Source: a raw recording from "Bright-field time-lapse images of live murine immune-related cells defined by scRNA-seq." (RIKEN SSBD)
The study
The depositors filmed single live mouse cells in bright field, isolated each with an automated cell picker, and assigned its type by single-cell RNA sequencing. One set covers three cell lines (T cell, leukemia, hematopoietic progenitor); another covers primary blood CD4+ T, CD8+ T and B cells.

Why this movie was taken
It is one of many in a collection pairing label-free movies with sequencing-defined cell types, and was not chosen for a particular event. It shows one cell typed as hematopoietic progenitor line; the three lines were apparently imaged as a mixture (inferred from the file name). Greyscale transmitted light, one focal plane, 20x objective; brightness is optical contrast and depends on focus, not a reporter. 30 frames, 1 min apart, 0 to 29 min. The field is 32 x 32 µm, enlarged 4x to 0.08 µm per pixel (original 0.32 µm), with fixed contrast and no frame averaging. The crop appears re-centred on the cell, so travel across the dish cannot be read. No treatment or control is recorded; medium, temperature and substrate are unknown.

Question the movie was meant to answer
What do the outline, size and internal bright-field texture of this cell look like, and do they change over 29 min?

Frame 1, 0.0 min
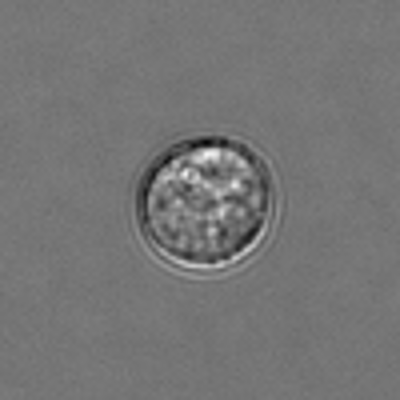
This is a single mouse haematopoietic progenitor-line cell, identified afterwards by its transcriptome, at rest in suspension or only loosely attached. Such progenitors generally combine a large nucleus with a thin shell of cytoplasm packed with ribosomes, mitochondria and vesicles. A contractile actomyosin cortex under the membrane holds the cell round, and local changes in cortical tension or actin assembly can produce blebs, ruffles or a polarised, crawling shape. Ion pumps and channels set its volume. Without labels, contrast comes from refractive index differences between medium, cytoplasm, organelles and chromatin, so the movie asks whether outline, size and internal texture hold steady over half an hour.

At the start the cell is nearly circular, about 10.5 µm across, with a smooth, unbroken margin and no visible bleb, lamellipodium or uropod, which fits even cortical tension and an intact membrane. Its interior is coarsely granular, with a small ring-like body near the upper-left margin that is probably a vesicle or lipid droplet. No nuclear boundary, metaphase plate or furrow can be made out, so cell-cycle stage stays open. The sharp grain and clean edge suggest a viable cell, though one frame cannot prove it; the uneven dark and bright rim is largely optical.

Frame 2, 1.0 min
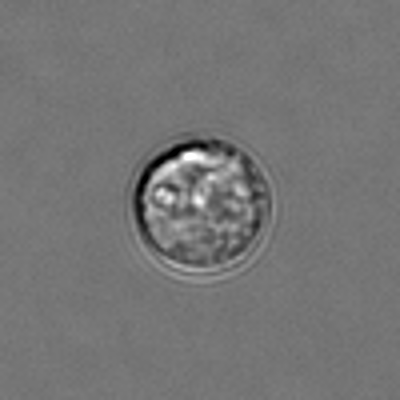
The cell holds its volume and cortical tension steady and probably turns by about 25-30° anticlockwise within one minute, carrying its contents with it. It stays round at about 10.5 µm, so there is no sign of swelling, shrinkage or polarisation. A pair of bright bodies enclosed by a dark border now lies toward the left. If this is the earlier ring-like vesicle or droplet, it has shifted by about 2 µm around the cell, and the bright arc under the upper margin has moved the same way. Central and peripheral texture also line up best after a turn of this size, which favours the loosely held cell rolling over transport of one organelle.

Many fine granules still cannot be matched. In other mammalian cells, vesicles such as lysosomes diffuse at roughly 0.003-0.07 µm² per second (PMC6316806), so random stirring alone could displace them by about 1-4 µm in a minute; tilt or a small focus shift would also alter the grain and rim. Along the upper-right margin the cortex looks less even, with a dark, grainy band just inside the edge. This could be slight ruffling or peripheral organelles, but no distinct bleb projects.

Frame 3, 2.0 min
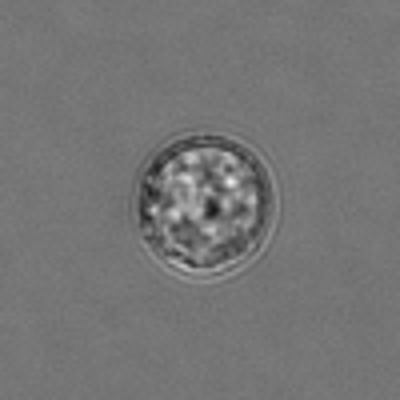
The cell keeps its volume and round form while its contents are reshuffled for a second minute running. It still measures about 10.5-11 µm across, so the membrane and volume control appear intact, but the paired bright bodies can no longer be found. A dark spot just over 1 µm wide now lies near the centre, perhaps a vacuole or a dense organelle. Its darkness alone cannot identify it, since contrast can reverse with focus.

The grainy, uneven edge seen earlier at the upper right is now smoother, while the left and lower-left periphery has become grainy and slightly angular. Rolling of a loosely held cell could carry one textured patch round like this; local cortical remodelling could also roughen the margin. Along the top and right, a smoother band about 1 µm deep surrounds the granular interior, possibly organelle-poor peripheral cytoplasm, but a focus change would produce a similar band. No bleb or leading edge projects.

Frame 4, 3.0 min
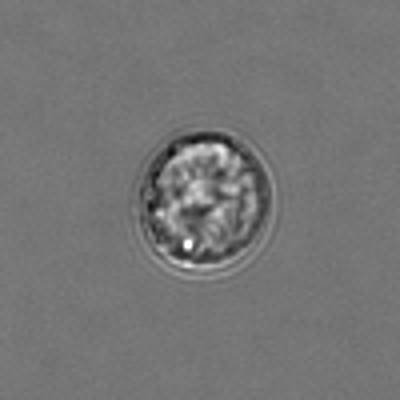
The cell again conserves its volume and rounded form, about 10.5-11 µm across, while its organelles rearrange, but this time some of its layout seems to persist. The left periphery stays grainy, and a small bright body there may be the same one, displaced by only about half a micron. That argues against a large roll in this interval. A small tilt, organelle movement or a focus change fits better.

The central dark spot gives way to a broader, fainter dark patch slightly to its left. If they are one structure, it has turned or shifted in depth, which weakens the idea of a compact spherical vacuole. A compact, very bright body, just under 1 µm wide, now lies near the lower-left margin. It is probably a lipid droplet or refractile vesicle brought into focus, since one frame cannot show that it newly formed. The interior looks more ridged than granular, but no nuclear boundary, bleb or protrusion is evident.

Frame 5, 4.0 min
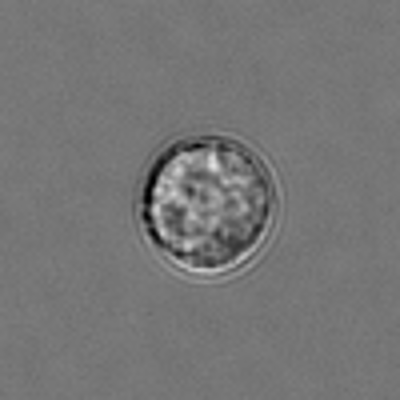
The cell holds its size and round form, about 10.5 µm across, while its organelles change arrangement or depth once more. The left cortex, grainy for the past two minutes, now has a smooth, sharp edge, and the texture reaching closest to the margin lies along the bottom and lower right. A loosely held cell turning over would move a patch like this without any cortical remodelling, and reversal of the roughness within a minute gives no support to lasting ruffling or blebbing.

The very bright body has gone, but a much fainter one sits at almost the same place. If it is the same droplet or vesicle, it has probably moved out of best focus rather than dissolved or been released; that would favour tilt or a depth change over a large roll. Granules now extend nearly to the right margin, so the smooth band there was probably a matter of orientation or focus, not a stable organelle-poor cytoplasmic layer.

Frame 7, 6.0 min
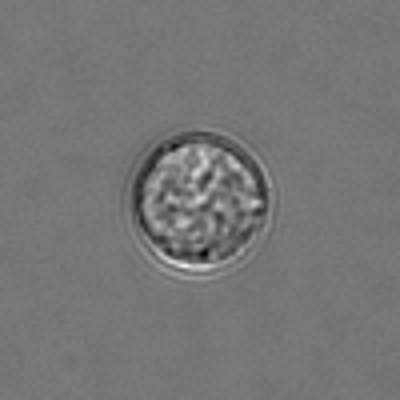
The cell keeps its volume and cortical integrity while its contents again change arrangement or depth. It stays near 10.5-11 µm across. At 5 min its upper-left shoulder was slightly angular, but by 6 min the outline was round again, so any local change in cortical tension was small and brief; a tilt could look the same.

Two small bright bodies, probably refractile vesicles or droplets, appeared near the cell centre at 5 min and cannot be followed to 6 min, when the interior has a finer, ridged texture. Such rapid turnover fits tilting, organelle movement or a focus change better than organelles forming and dissolving each minute.

A smooth peripheral band about 1 µm deep now runs from the left over the top to the right, while granules still reach the lower margin. Its return leaves open a thin, uneven organelle-poor zone seen only in some orientations, though defocus could produce it too. A bright body just inside the right margin does not project as a bleb.

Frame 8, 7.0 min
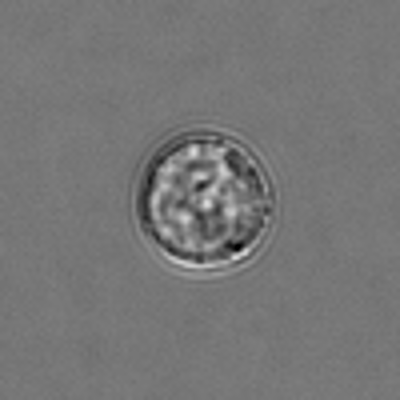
The cell keeps its volume and round form, about 10.5-11 µm across, but its contents now look lopsided. A coarsely granular domain roughly 7-8 µm wide sits toward the left, partly outlined by a pale arc, while a crescent of flatter, finer texture some 2 µm deep occupies the right side. This could be an off-centre nucleus beside an organelle-containing cytoplasmic cap, common in blood progenitors, but without a continuous envelope or a DNA label it remains a guess, and focus alone might produce the contrast.

Near the centre, a slanted dark body and a bright body below and left of it lie within about half a micron of similar features a minute ago. If they are the same, the cell did not roll far; a modest tilt or depth change fits better. A very dark body near the lower-right margin may be the one previously at the bottom, but the 3 µm gap makes that uncertain. The upper-right periphery is patchy and its edge slightly beaded, without a projecting bleb.

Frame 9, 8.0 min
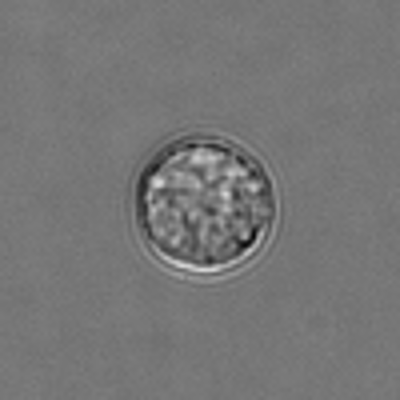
The cell keeps its volume and rounded cortex, still about 10.5-11 µm across, while its interior changes much more than its edge. The slanted dark body and bright neighbour near the centre can no longer be matched, yet several peripheral features probably persist. The very dark body at the lower right lies within about 1 µm of its earlier place, now drawn out along the margin, and a small dark spot at the bottom and two at the upper right remain close to their former positions. A large roll should have displaced these together, so organelle movement within the cell, a slight tilt or a depth change fits this minute better.

The lopsided layout has not lasted: granules now spread nearly across the whole cell and the pale arc has gone. That weakens the earlier guess of an off-centre nucleus beside a cytoplasmic cap. The cortex forms no bleb or protrusion.

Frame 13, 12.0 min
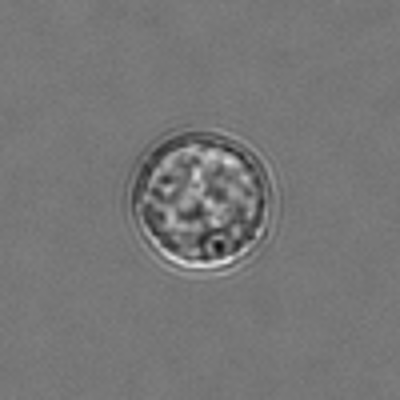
The cell keeps its volume and round form, about 10.5-11 µm across, while one dense organelle near the cortex becomes traceable. The dark body drawn out along the lower-right margin at 8-9 min gives way by 10 min to a compact, nearly round body about 1 µm wide, probably the same structure. Relative to the cell, it shifts about 1.7 µm along the periphery toward the bottom by 11 min, then only about half a micron inward by 12 min, when a pale ring surrounds it.

It is probably a refractile droplet or large vesicle; the ring could be a vacuole's border, but diffraction around a slightly defocused droplet looks similar. Such an uneven pace fits a brief partial turn of the cell or intermittent transport. The other granules cannot be matched well enough to decide.

At 11 min the upper-left cortex is flattened, then rounds by 12 min, suggesting a brief local shape change or tilt, without a bleb.

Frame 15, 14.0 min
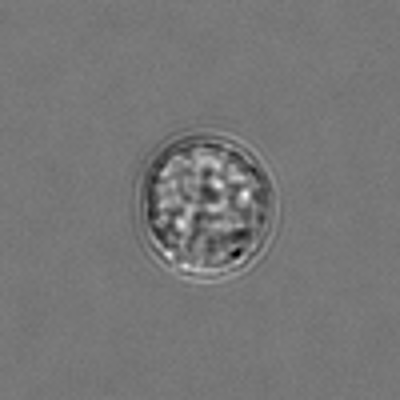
The cell keeps one dense organelle at the edge of its cytoplasm while the rest of its contents change arrangement or depth. The dark body stays within about 0.3 µm of its place at 13 min, then shifts about 0.7 µm by 14 min, back along the cortex toward the lower right. Two bright spots on the lower-left margin hold nearly the same places from 13 to 14 min, so a large roll is unlikely. Local organelle movement, a small tilt or a depth change fits better. The dark body's pale ring has gone by 13 min, which favours a focus-dependent halo around a droplet or vesicle over a lasting vacuole border.

By 14 min the cell is slightly oval, about 10 by 11 µm, perhaps through a mild change in cortical tension or by tilting to show another profile. With no bleb or protrusion, this does not establish polarisation or a volume change.

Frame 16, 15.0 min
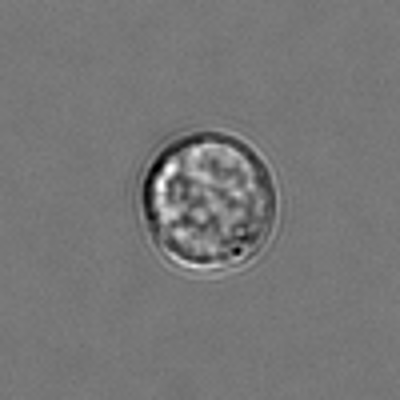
The cell holds its dense cortical organelle in place while the texture around it changes, which suggests that this minute brings little rolling. Relative to the cell, the dark body at the lower right stays within about 0.3 µm of its 14-min position. It now looks rounder and just under 1 µm wide, still consistent with a droplet or dense vesicle. The two bright spots on the lower-left margin have merged into a smooth rim or been lost, and most central granules cannot be matched. The softer grain and the rim's change all round the cell point largely to a focus shift, although organelle movement could add to it.

The smooth peripheral band, about 1 µm deep, returns from the left over the top to the right, with bright granules lining its inner edge at the upper left. An organelle-poor cortical zone remains possible, but defocus could produce the same contrast. The cell probably keeps its slight oval, still about 6% longer in much the same direction as at 14 min. A small, slow relaxation of cortical tension or a tilted, slightly uneven body would explain that, and rim optics may add to it; without a leading edge or tail it is no evidence of polarisation.

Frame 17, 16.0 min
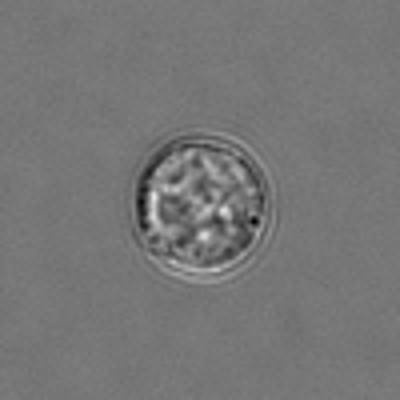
The cell keeps its volume and round cortex, about 10.5-11 µm across, but probably turns partway within this minute. The dark body at the lower right, if it is the same one, has travelled about 3.5 µm along the periphery to the right side, staying just inside the membrane and still just under 1 µm wide. The bright granular streak lining the upper-left periphery seems to have passed to the left side, which is the same sense of rotation. A partial turn of a loosely held cell would carry both, though the dark body moves through about 45° and the streak through only about 25°, so tilt or organelle movement may add to it. Motor transport alone would be fast enough for the dark body, but would not explain the shared direction.

Two bright bodies now lie below and to the right of the centre, probably vesicles or droplets brought into focus. The extra fine rings along the upper edge are more likely diffraction than cortical folds, and no bleb or protrusion forms.

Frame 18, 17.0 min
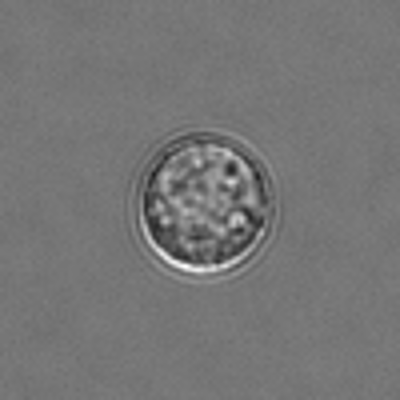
The cell keeps its volume and round cortex, about 10.5 µm across, and may have gone on turning in the same direction, but this minute's evidence is weaker than the last. A dark body now lies at the upper right. If it is the same droplet or vesicle, it has moved about 4.5 µm around the cell, through roughly 70°, and now lies slightly further inside the margin. A bright body toward the lower right could be the one previously below the centre, since it keeps its distance of about 4 µm from the dark body and would have moved through a similar angle. That would favour rolling of the loosely held cell over motor transport of one organelle.

The rest of the cell does not bear this out: the finer texture fits no turn in the image plane, and the bright streak at the left does not reappear at the bottom, where the same turn would carry it. The cell may have rolled out of the plane, its organelles may have moved separately, or other bodies may have come into focus.

The lower-right body is about 1 µm wide and partly bordered by a dark arc, perhaps a vacuole or clustered vesicles. The right margin looks interrupted there, but no bleb projects and the cell does not shrink, so this gives no evidence of a membrane breach.

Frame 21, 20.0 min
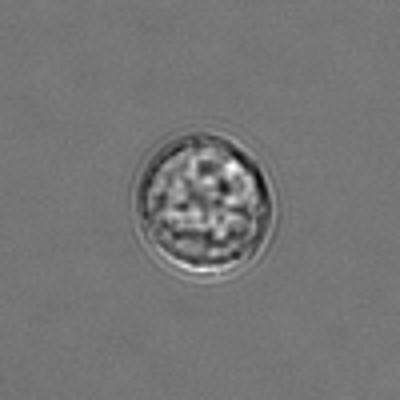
The cell keeps its volume and surface intact, about 10-11 µm across, and by 20 min has probably turned again, by 20-25° in the same anticlockwise sense as at 15-16 min. The bright body at the lower right moves about 1 µm per minute toward the middle until 19 min, at nearly constant height. A loosely held cell rolling about another axis could carry it this way, as could organelle transport.

The dark body is lost at 18 min. A dark pair at 19 min lies within about 1 µm of its 17-min place, so the droplet or vesicle may have returned to focus, but its identity is uncertain. From 19 to 20 min two dark bodies at the upper right and a bright one right of centre all swing round by about 15-30°, the peripheral texture agrees, and the bright body below the centre passes to a smaller spot lower right. Such a shared shift favours another partial roll over transport of single organelles.

At 20 min a dark band separates the coarse interior from a flatter lower zone, perhaps organelle layering or optical shading; it does not identify a nucleus. The cell is mildly oval at 18-20 min, reaching about 7-8% longer one way, with a slightly flattened upper-right cortex at 20 min, perhaps through altered cortical tension or tilt. The right margin no longer looks interrupted, which further argues against a breach, and no bleb or protrusion forms.

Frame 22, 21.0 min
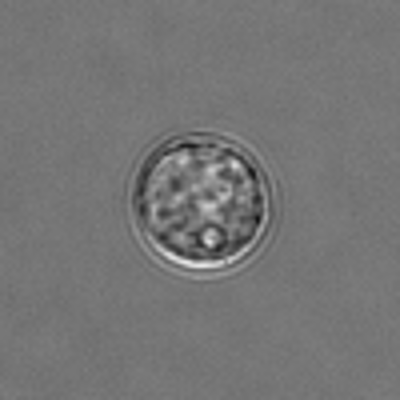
The cell restores its round outline and keeps its volume, about 10.5 µm across, while one large vesicle-like body comes into view in the lower cytoplasm. The body has a bright core about 1.5 µm wide and a dark surround that brings it to roughly 2.5 µm. It could be a vacuole, a cluster of vesicles or a refractile droplet; the dark surround may be diffraction rather than a membrane. A small bright spot lay about 1 µm away at 20 min, and the bright body followed to 19 min was heading this way, so it has probably moved or come into focus rather than formed within a minute.

A bright granule just inside the upper-right cortex stays within about half a micron of its place, which argues against a large roll. The dark band and flatter lower zone have gone, making stable organelle layering unlikely. The upper-right cortex has rounded again without a bleb, so its flattening was brief and does not mark polarisation.

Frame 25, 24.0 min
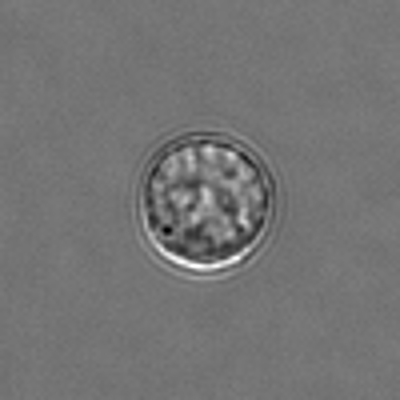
The cell keeps its volume and rounded cortex, about 10.5 µm across, while a refractile organelle appears to change depth in the lower-left cytoplasm. A compact bright body just under 1 µm wide at 23 min is replaced at 24 min by an equally compact dark one about 0.9 µm closer to the left margin. They are probably one lipid droplet or dense vesicle whose contrast reversed as it moved through focus. If so, the earlier separation of bright and dark bodies into different organelles is less secure.

The larger bright body seen at 21 min could be the same structure, but a 3 µm gap and its loss at 22 min leave this uncertain. A bright patch at the upper-right periphery stays within about 1 µm throughout, favouring local organelle movement or slight tilt over a large roll. The lower-left edge, rough at 22 min, and the right side, slightly angular at 23 min, both smooth out, with no bleb or lasting polarisation.

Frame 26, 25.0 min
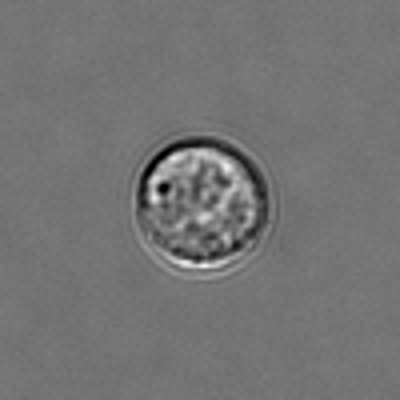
The cell keeps its volume and rounded cortex, about 10.5 µm across, while one dense organelle appears to change place. The dark body in the lower-left cytoplasm gives way to a similar one, about 1 µm wide, on the upper left. If it is the same droplet or vesicle, it has moved about 3.5 µm, through nearly 60° around the cell and slightly inward.

The cause stays open. A dark spot and a bright patch at the upper right lie within about 1 µm of similar features a minute ago, which would argue against a turn in the image plane. Yet the texture as a whole, including that upper-right region, matches the previous minute no better than chance, so those matches may be coincidental and a roll out of the plane remains possible. Independent movement needs no special speed: 3.5 µm in a minute averages about 0.06 µm per second, against roughly 0.2-0.7 µm per second for directed lysosome runs in other mammalian cells, and faster random diffusion could also cover it (PMC6316806). A different droplet coming into focus is equally possible, since the broad dark rim now running over the top and right points to a focus shift. The cortex shows no bleb or polarisation.

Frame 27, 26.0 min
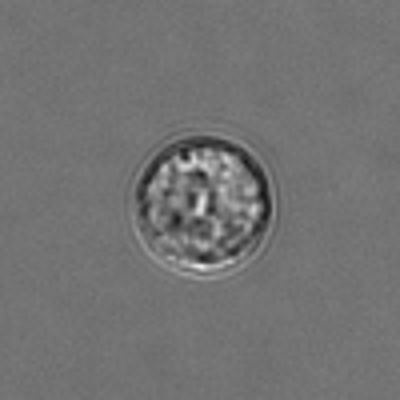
The cell keeps its volume and round cortex, about 10.5 µm across, while its organelles are again rearranged and the dense one can no longer be followed with confidence. Two dark bodies now lie about 3 µm from its last place: a small one against the upper-left cortex, edged by a bright crescent, and a more diffuse one in the lower-left cytoplasm. The upper one would continue the same sense of travel around the cell, so a droplet or vesicle still being transported is plausible but unproven.

Dark patches along the bottom and lower-right periphery stay within about 0.6 µm, which argues against a whole-cell turn, although the rim's own optics could contribute to them. The bright body below the centre may have become the rod now about 1 µm higher, some 1.8 µm long and flanked by dark bars. It could be an elongated organelle or two overlapping vesicles, and it is too short to suggest a metaphase plate. No bleb or protrusion forms.

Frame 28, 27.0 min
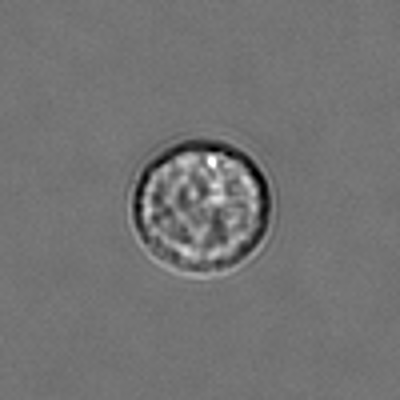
The cell keeps its volume and round cortex, about 10.5-11 µm across, while a refractile organelle near its surface probably changes both place and depth. The small dark body against the upper-left cortex gives way to a very bright one, about 0.8 µm wide, just inside the top margin. If it is the same droplet or vesicle, it has moved about 2.4 µm, through some 30° in the sense of travel proposed since 24 min, with its contrast reversed by crossing focus. A different droplet coming into focus remains possible, because the dark rim has thickened nearly all round, which points to a focus shift.

The central rod has shortened to a small bright spot, about 1 µm away and still flanked by dark bodies, if they are the same. That fits a vesicle or overlapping vesicles seen differently, not a lasting elongated organelle. The dark patches along the bottom have blended into the rim, so they were weaker evidence against a whole-cell turn than I suggested. No bleb or protrusion forms.

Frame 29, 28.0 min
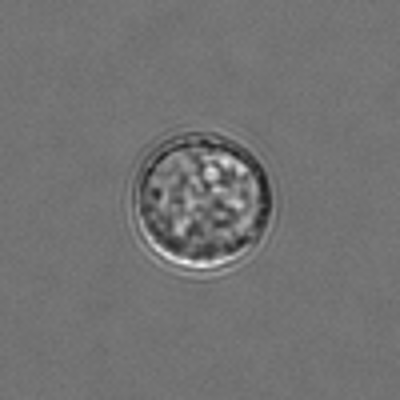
The cell keeps its volume and round cortex, about 10.5 µm across, while a vesicle or droplet in the upper cytoplasm probably moves inward or changes depth. The very bright body under the top margin is replaced by a dimmer, rounder one about 1.2 µm wide, some 1.1 µm deeper into the cell. If they are the same, it has left the path along the periphery proposed since 24 min, so directed transport around the cell now looks less likely than irregular movement or different organelles passing through focus. A fainter bright patch lay closer to this place a minute ago and could be the true predecessor.

A bright bar just below it and a dark spot near the left cortex each stay within about 0.3 µm of similar features. The rest of the texture does not match the previous minute better than chance, so these two alone cannot exclude a roll. The rim has thinned over the top and turned bright along the bottom, so focus or tilt has changed. No bleb or protrusion forms.

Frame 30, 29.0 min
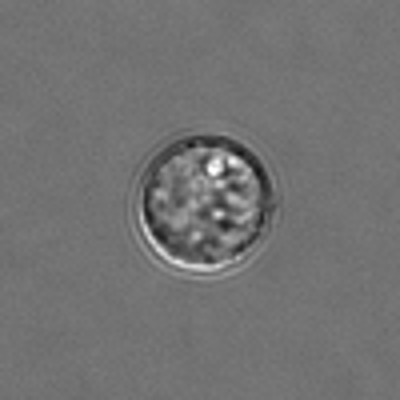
The cell keeps its volume and round cortex, about 10.5 µm across, and for this minute its organelles largely hold their layout. The round body in the upper cytoplasm is probably the same vesicle or droplet, still about 1.2 µm wide but brighter, and it has moved only some 0.3-0.5 µm back toward the margin. Both the central and the peripheral texture stay recognisable, with a turn of no more than about 5°, so little rolling, transport or focus change occurs. This is the best-kept minute of the movie, which shows that the cell's contents need not rearrange every minute.

The rim is interrupted on the right by a smudge reaching perhaps half a micron outside the cell. It could be a tiny ruffle or early bleb, or debris or optical blur; with no later frame, this cannot be settled.

Over 29 min, size and outline hold with only mild departures from round, as an intact cell with an even cortex would show. The texture keeps changing, but movement within the cell cannot be cleanly separated from rolling or focus.

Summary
This haematopoietic progenitor-line cell stays rounded, as expected when membrane ion transport sets its volume and an actomyosin cortex keeps surface tension nearly even. Its profile remains about 10.5-11 µm across from 0 to 29 min, with mild ovality of about 5-8% at 3-4, 14-16 and 18-20 min. The long axis keeps nearly the same direction each time, so tilt or rim optics may contribute. It neither polarises nor divides, and no definite bleb forms.

Its contents look different almost every minute. A dense peripheral body, probably a lipid droplet or vesicle, can be followed with fair confidence from 10 to 15 min. At 0-1, 15-16 and 19-20 min the central and peripheral texture shift together by about 20-30° in the same sense, which suggests partial rolling of a loosely held cell; at 23-24 and 28-29 min the layout is largely kept. In most other minutes the texture matches the frame before no better than chance. Compact bodies seen from 23 to 29 min change place and contrast, but may not be one organelle. Organelle movement, rolling and focus shifts probably all contribute; one plane at one-minute intervals cannot separate them. Viability and rest are inferred from the intact outline and lack of shape change, not measured.

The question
The movie answers this partly. Outline and size are clear: the cell is a smooth, nearly circular body about 10.5-11 µm across, and the frames at 0, 6, 15, 24 and 29 min show no lasting change. Because 0.5 µm in diameter equals roughly 15% in volume for a sphere, smaller volume changes could be missed. The cytoplasm is coarsely granular or ridged, with occasional compact refractile bodies (15, 24 and 29 min) and no reliable nuclear boundary. That texture clearly changes, but the movie does not establish why. Rapid texture turnover is not special to this cell: it is similar in five other movies of the dataset, including progenitor, T-cell and leukemia lines. The smooth outline is less typical: two other isolated progenitors are larger, angular and change outline throughout. The rim tends to stay dark above and bright below while the contents change, so this asymmetry is probably optical. One cell cannot define its type.

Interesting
1. The cell may carry one or a few dense peripheral organelles, seen at 10-17 and 23-25 min. They could be lipid droplets, informative about metabolism, or lysosomes. I am fairly sure such a body exists, but unsure of its identity or number. BODIPY and LysoTracker with z-stacks would tell.

2. Three partial turns in the same sense suggest passive rolling, with moderate confidence. At 24-25 min a dense body seems to move about 3.5 µm, but the rest of the cell cannot be shown to stay put, so separate transport has low confidence. Directed or random organelle movement in other mammalian cells could be fast enough (PMC6316806). Imaging every second with surface beads and labelled organelles, with or without nocodazole, would separate them.

3. This cell's cortex is unusually quiet beside the two other isolated progenitors. It could be resting, detached or poorly active. A stiff, round cortex also marks mitosis in other cells (PMC3763371), but no chromosome plate is seen. At 29 min, a smudge reaching perhaps half a micron beyond the right margin could be a small ruffle or the start of a bleb, or only debris or blur. Confidence is low. Longer imaging with membrane, DNA and F-actin labels, plus blebbistatin, would test this.

